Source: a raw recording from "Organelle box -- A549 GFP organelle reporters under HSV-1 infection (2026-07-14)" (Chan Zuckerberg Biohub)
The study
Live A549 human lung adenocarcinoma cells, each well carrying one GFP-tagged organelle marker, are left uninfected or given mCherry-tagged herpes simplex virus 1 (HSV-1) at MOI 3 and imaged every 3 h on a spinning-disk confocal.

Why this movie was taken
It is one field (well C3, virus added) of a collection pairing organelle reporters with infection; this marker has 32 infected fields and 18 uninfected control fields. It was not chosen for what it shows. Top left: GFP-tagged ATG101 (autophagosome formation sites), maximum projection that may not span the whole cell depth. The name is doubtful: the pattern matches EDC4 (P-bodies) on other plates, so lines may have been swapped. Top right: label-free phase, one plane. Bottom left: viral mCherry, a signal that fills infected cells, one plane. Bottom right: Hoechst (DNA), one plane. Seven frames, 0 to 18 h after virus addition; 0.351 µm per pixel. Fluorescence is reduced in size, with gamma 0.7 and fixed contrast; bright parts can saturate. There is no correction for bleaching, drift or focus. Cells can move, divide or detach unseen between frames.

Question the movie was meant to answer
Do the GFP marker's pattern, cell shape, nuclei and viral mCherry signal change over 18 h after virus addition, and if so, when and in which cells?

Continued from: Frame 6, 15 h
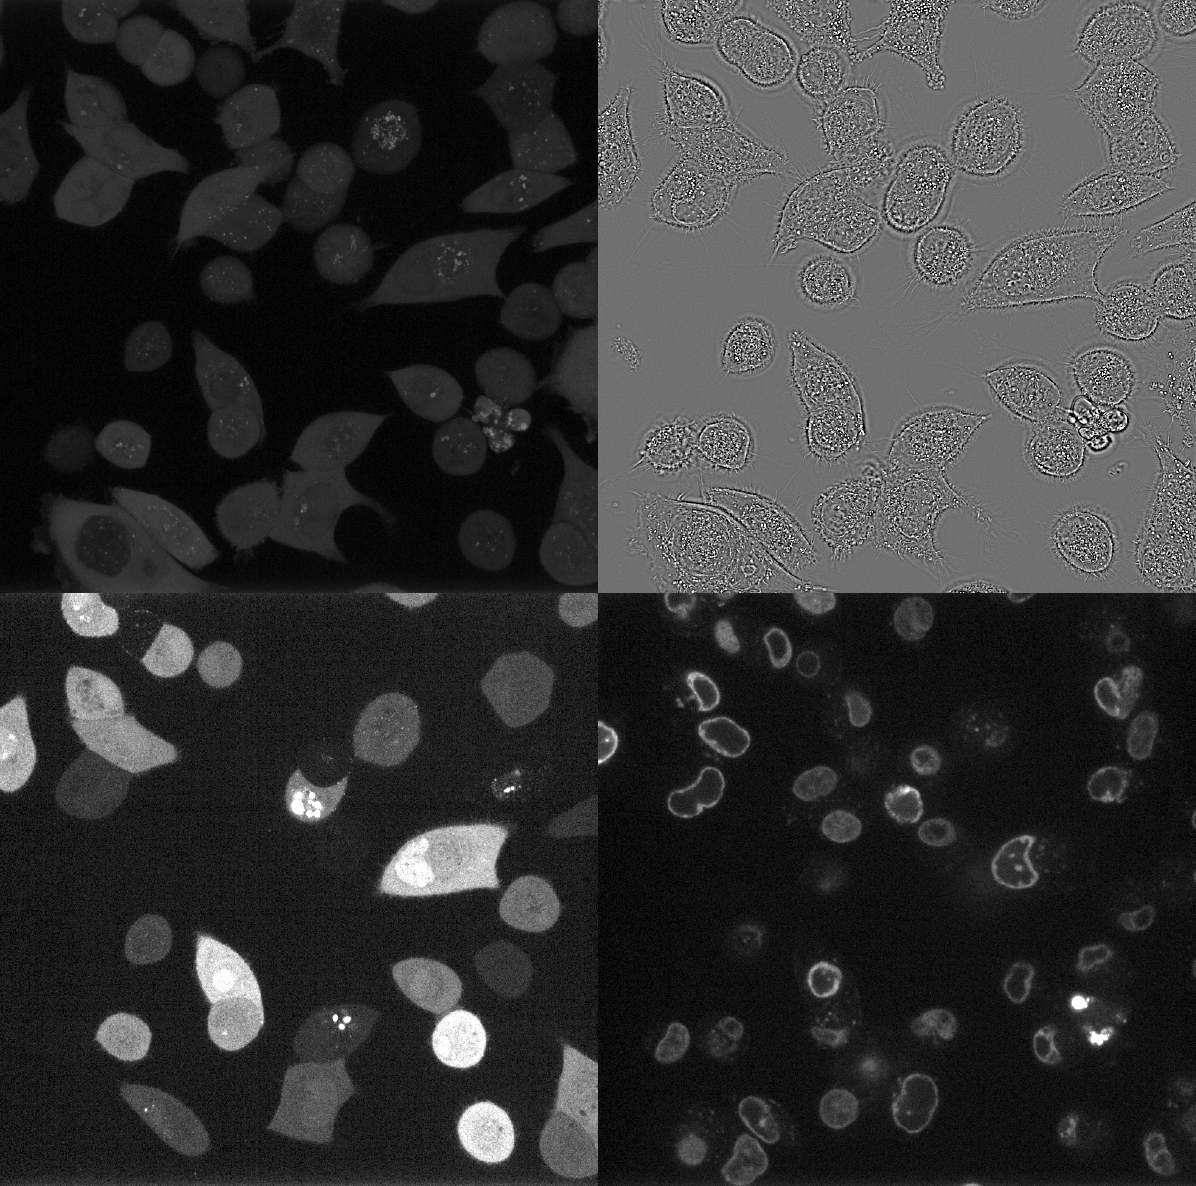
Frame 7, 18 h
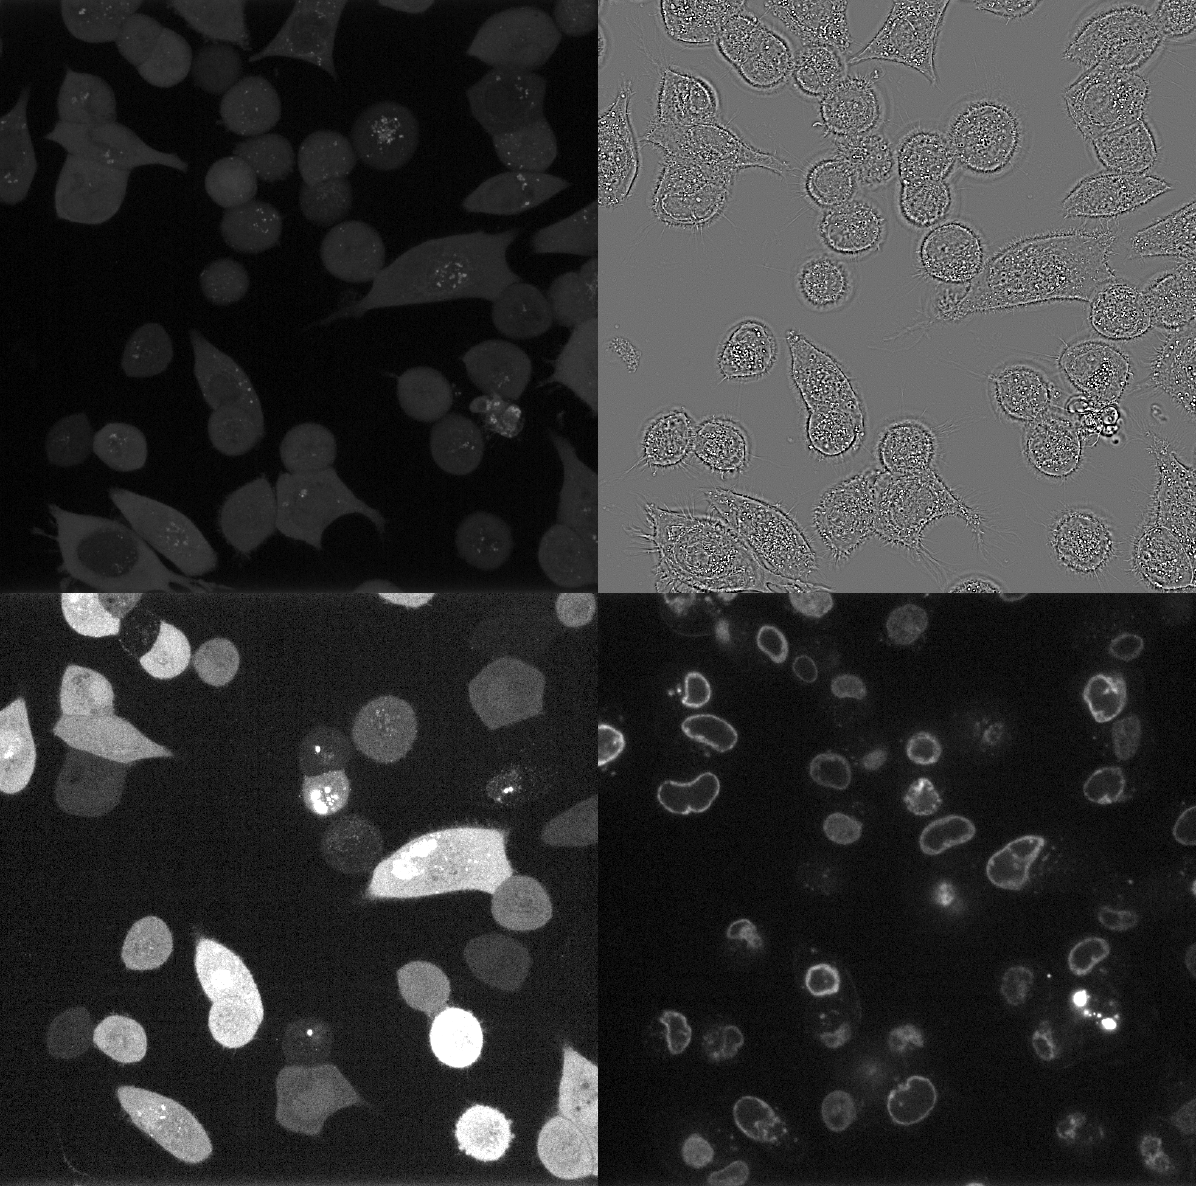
Infection is now late in the leading cells while others are still building up viral expression; about three quarters of measurable cells are mCherry-positive. The dim cell wrapped by a positive neighbour has brightened and has one prominent focus, and the round cell beside the crescent-nucleus cell has gained mCherry while its nucleus has become a hollow rim. Both were barely positive at 15 h. Spread from neighbours or slow primary infection could explain them. A spindle cell near the lower edge has brightened strongly, but the dim cell with early foci has rounded without catching up.

In the crescent-nucleus cell, the nucleus is less indented and its mCherry mass extends through the lengthened interior, while a few small mCherry dots now stand out in the mCherry-poor hollow with the GFP cluster. The round cell with a GFP cluster also has more mCherry granules there. This could be cytoplasmic virion assembly, although in epithelial cells HSV-1 is known to use dispersed peripheral sites (PMC11265375); gathered lysosomes remain plausible, so the clusters cannot identify the GFP marker.

Two spread neighbours have rounded without detectable mCherry; one nucleus appears newly rimmed, suggesting infection ahead of reporter. Few nuclei have fragmented despite widespread rounding, so most infected cells seem to persist rather than disintegrate by 18 h.

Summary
HSV-1 turns these cells' nuclei into sites of viral replication, and the cells do so asynchronously. At 0 h they are spread, with GFP-marker puncta, textured nuclei and no viral mCherry. By 3 h puncta are fewer and fainter, but uninfected fields lose them too. By 6 h many cells are retracting and rounding, two are faintly and a third barely mCherry-positive, and DNA is being displaced in a few nuclei. About a dozen cells are positive at 9 h and more than 20 at 12 h, when nuclear mCherry signal enlarges and chromatin is pushed into thin rims, as known for expanding HSV-1 replication compartments (PMC6832731). At 15 h mCherry fills the DNA-poor interior of the crescent nucleus. By 18 h about three quarters of measurable cells are positive, and a few small mCherry dots lie in the cytoplasmic hollow beside that nucleus, possibly late virion assembly. GFP puncta cluster beside or over the nucleus in a few positive cells. One cell, already round at 0 h, fragments, apparently by apoptosis, without mCherry; most rounded cells persist to 18 h.

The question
All four features change, but not all because of infection. Puncta per cell area fall about 40% by 3 h and then stay roughly level; three uninfected fields fall by 20 to 50% at 3 h and are lower still by 18 h, so this loss is not a viral effect. Central clusters, from 9 to 12 h in a few positive cells, are the marker change more likely tied to infection. Cell cover falls from 74% to 32% of the field, in cells with and without detectable mCherry, while uninfected cells spread to cover more, so retraction and rounding go with added virus. Chromatin displacement begins at 6 h and reaches about 13 of 31 measurable nuclei at 18 h, against at most one in each uninfected field. mCherry appears at 6 h and strengthens through 18 h. The 6, 9 and 15 h frames show this order best. What makes mCherry-negative cells round, and the marker's identity, are not settled; bleaching and focus also limit the GFP reading.

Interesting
1. Cells round, and occasionally rim their nuclei, before mCherry is detectable. Many round cells at 6 h lack reporter, and one nucleus becomes rimmed at 18 h in a cell still at background. The cell that later forms the crescent nucleus is not an example: it is already barely positive when its nucleus hollows at 6 h. Early viral proteins could act before the reporter accumulates. I am fairly confident for rounding in virus-added wells, less so for the single nucleus. Test: ICP4 or ICP8 staining by single-cell timing, with UV-inactivated virus and vhs-null virus.

2. In the crescent-nucleus cell, GFP puncta gather from 9 h against the nuclear concavity, in an mCherry-poor zone that gains a few mCherry dots by 18 h. This could be a cytoplasmic assembly area pressing on the nucleus, although HSV-1 assembly in epithelial cells is usually dispersed (PMC11265375), or gathered lysosomes. Hoechst speckles nearby overlap little with the puncta. Confidence is moderate for the spatial link and low for identity. Test: Golgi, LAMP1, EDC4 and capsid staining, unlabelled-cell controls and correlative electron microscopy.

3. Some cells hold bright nuclear-region mCherry foci with little diffuse signal. One rounds by 18 h while still dim; another keeps its foci from 12 to 18 h inside a hollowed nucleus with barely any cytoplasmic mCherry. The second suggests that chromatin remodelling can proceed while bulk reporter stays low, so expression and assembly may be uncoupled rather than simply stalled. The pattern is clear, the cause speculative. Test: faster 3D imaging with ICP8 and capsid labels, with and without a viral polymerase inhibitor.

